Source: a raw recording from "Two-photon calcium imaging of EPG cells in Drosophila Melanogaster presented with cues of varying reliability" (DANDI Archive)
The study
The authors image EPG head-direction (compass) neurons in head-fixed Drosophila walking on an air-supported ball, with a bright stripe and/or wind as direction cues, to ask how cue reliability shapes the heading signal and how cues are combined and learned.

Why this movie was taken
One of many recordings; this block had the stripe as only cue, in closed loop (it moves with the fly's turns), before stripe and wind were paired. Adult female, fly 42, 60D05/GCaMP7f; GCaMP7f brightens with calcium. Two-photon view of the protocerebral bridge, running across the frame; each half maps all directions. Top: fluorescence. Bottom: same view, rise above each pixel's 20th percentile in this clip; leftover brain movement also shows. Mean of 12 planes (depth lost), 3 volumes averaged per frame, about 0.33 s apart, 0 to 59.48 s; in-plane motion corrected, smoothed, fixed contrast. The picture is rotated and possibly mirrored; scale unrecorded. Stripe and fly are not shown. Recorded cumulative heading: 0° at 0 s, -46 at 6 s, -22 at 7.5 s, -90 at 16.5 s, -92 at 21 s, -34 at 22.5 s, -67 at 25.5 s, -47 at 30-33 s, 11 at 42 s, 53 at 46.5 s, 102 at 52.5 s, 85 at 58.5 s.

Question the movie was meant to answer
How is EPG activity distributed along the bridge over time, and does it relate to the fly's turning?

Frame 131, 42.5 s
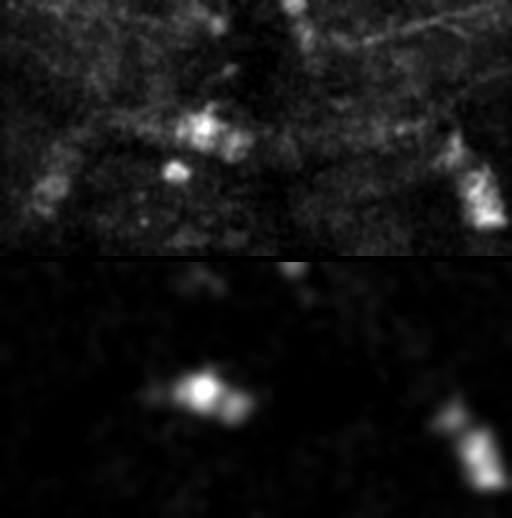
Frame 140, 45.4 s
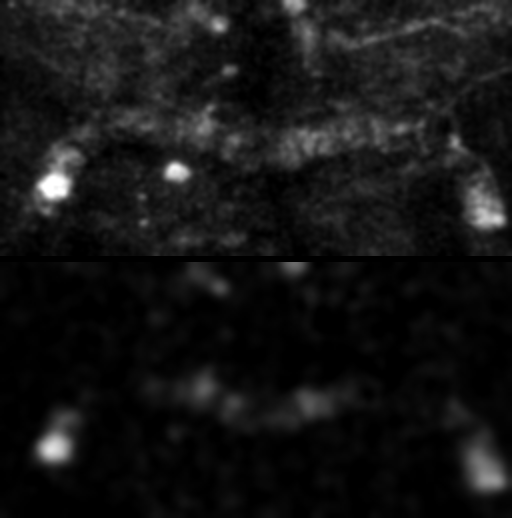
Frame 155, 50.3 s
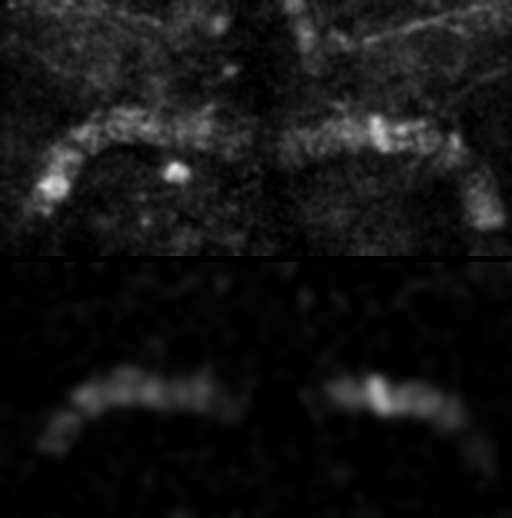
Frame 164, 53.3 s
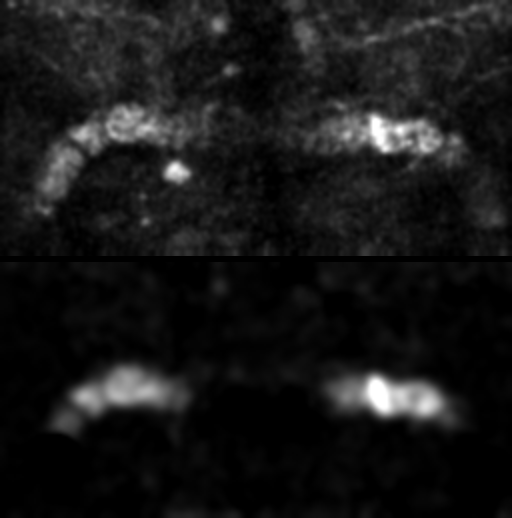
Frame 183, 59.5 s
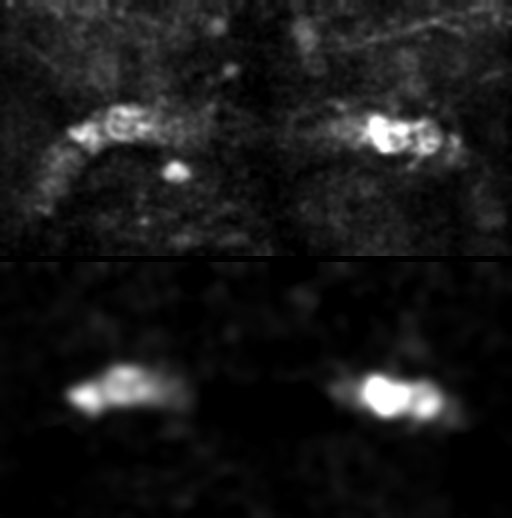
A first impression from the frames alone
The compass offset slips during a sustained turn, then is stable at a new value. Seen: from 43.5 to 45.4 s the bump drifts back and then jumps toward the first half's tip while recorded heading rises from 4° toward 53°, against the sense seen earlier. It spreads at 49.7 s and is sharp opposite the seam by 53.3 s, where it holds for about 6 s. Heading before 42 s lay between -92° and about 11°, so the slip occurs as the fly enters headings not visited earlier in this clip. Inference: the stripe-to-compass mapping may be weak or conflicting for these headings, or the stripe may have passed out of good view, letting the bump run free until visual input captured it at another position. Established: visual input reaches EPGs through plastic ring-neuron inhibition, so a heading-dependent mapping is plausible.

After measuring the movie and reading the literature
Fly compass loses track during one turn
In one fly, during a turn of about 90 degrees, the activity peak that stands for heading moved the wrong way, weakened and spread for about six seconds, then re-formed about 60 degrees away from where its earlier relation to heading predicted, but the clip ends too soon to say whether that change lasted.

What cannot be tested comes first: stripe position, full-rate heading and the offset after the clip are not available, so cause and persistence stay open. This is one event in one fly.

EPG neurons signal heading by the position of an activity bump, copied in each half of the bridge. When the fly turns the bump should move by the same angle, keeping a constant offset. The first reader saw the offset slip in a sustained turn and settle at a new value.

The slip is seen. I decoded the bump from the top panel, from both halves and each alone. At 42-45 s it sat at -74 degrees with heading near 13. By 45-49 s heading averaged 54, but the bump had moved back to -33, an offset change of about 80 degrees. Amplitude halved, the bump widened, and at 49.7 s a single-bump fit explained a quarter of the profile. By 53 s a strong, broad bump had re-formed near 150-160. Both halves agree, and image shift and background are steady.

Is the new value real? For the last 7 s the offset is -109, against -47 before. None of 36 earlier overlapping 7 s windows differs that much, and a gain fitted before the slip leaves an error of -68 degrees. That supports the first reader. Against it, the bootstrap range of that error covers almost the whole circle, a similar offset appeared briefly at 18.5-21 s, and in the last 7 s heading hardly changes while phase does not follow it in the right sense. A bump simply staying put would look the same. A gain of 1.5 would remove the shift, but the data before the slip do not support it.

Slips are not tied to unvisited headings: 4 of 6 runs of large offset change begin before 42 s. Brief slips are frequent in 3 of 5 other movies and rare in 2 of 5; fly 39 followed two turns with almost constant offset under the same decoder. The full event with a shifted plateau occurs in 1 of 6.

Averaging 12 planes and 3 volumes could blur fast bump movement and add to the spread, but would not by itself move the bump for several seconds. Choosing the clip for most turning favours slips, and its end hides persistence. Heading is sampled every 1.5 s, and the Methods describe smoothing of ball position; this remains a serious rival.

I judge a transient tracking lapse followed by a shifted offset of unknown duration most likely (about 50%); weak anchoring to the stripe is inference. The nearest paper opened, PMC12321575, already treats variable offsets and wide bumps as central measures. What is left is the time course of one slip.

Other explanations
1. Lapse followed by return to the same loose heading-phase relation: about 25%. For: at gain 1.2 the final error is -33 deg, at 1.5 it is +8. Against: gain fitted before the slip is 0.95 (bootstrap 0.05-1.3), which excludes 1.5; a random re-formation would fall within 62 deg of prediction about a third of the time, so nearness proves little.
2. Limits of the heading record: about 20%. Ball position was unwrapped and LOWESS-smoothed according to the Methods; whether the supplied trace was smoothed is unknown, and it is sampled every 1.5 s. For: best-fit slopes above 1 in flies 42 (-1.3), 37 (-1.8), 31 (-1.6) and 47 (-1.2). Against: slopes of -1.0 in flies 39 and 41; recorded steps are small at 42-52 s. Frame-to-frame correlation of heading and phase in fly 42 is weak (r -0.27 for 1.5 s steps).
3. The first reader's cause, weak or conflicting mapping at unvisited headings or a stripe out of view: not tested, included as one possible cause under the best explanation. The panorama spans 360 deg, but a stripe behind the fly could go unseen.
4. Imaging artefact: about 5%. Both halves agree and background is steady.

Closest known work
Nearest opened: PMC12321575 (passages): same preparation and dataset, offset variability and bump width as readouts of cue informativeness. Left as new: only the time course of one slip in one fly, which the text read does not describe.
PMC5440168 (passages): bump tracks heading in darkness with drift and larger low-frequency shifts; suggests a weaker bump destabilises the compass. Differs: darkness or P-EN block.
PMC12724720 (passages): bump-ball offset highly variable in darkness, consistent with a cue; a small subset of flies remap between trials. Its low-amplitude caution concerns EL versus EPG phase.
PMC9729112 (passages): ExR2 activation makes a cell's preferred cue position less variable, sometimes shifted; excludes cue positions behind the fly (150-210 deg).
PMC10060160: abstract only, drift and reorientation of head-direction populations.
PMC4704792, PMC7753972, PMC7115876: could not be opened, leads only.

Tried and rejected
- My first reading, that the bump largely returned to its expected place, was weakened: 0 of 36 earlier 7 s windows reach the final deviation, and the gain fitted before the slip does not support 1.5. I now rank it as a rival.
- Two simultaneous bumps: not robust to scaling and present elsewhere.
- Movement the long way round the ring: direction of the jump depends on normalisation.
- Brain motion or focus: no matching change in shift or background.
- Hidden full turn between 1.5 s samples: needs over 300 deg in one step; unlikely, not excluded.
- The first two-peak script failed and was corrected in a check.

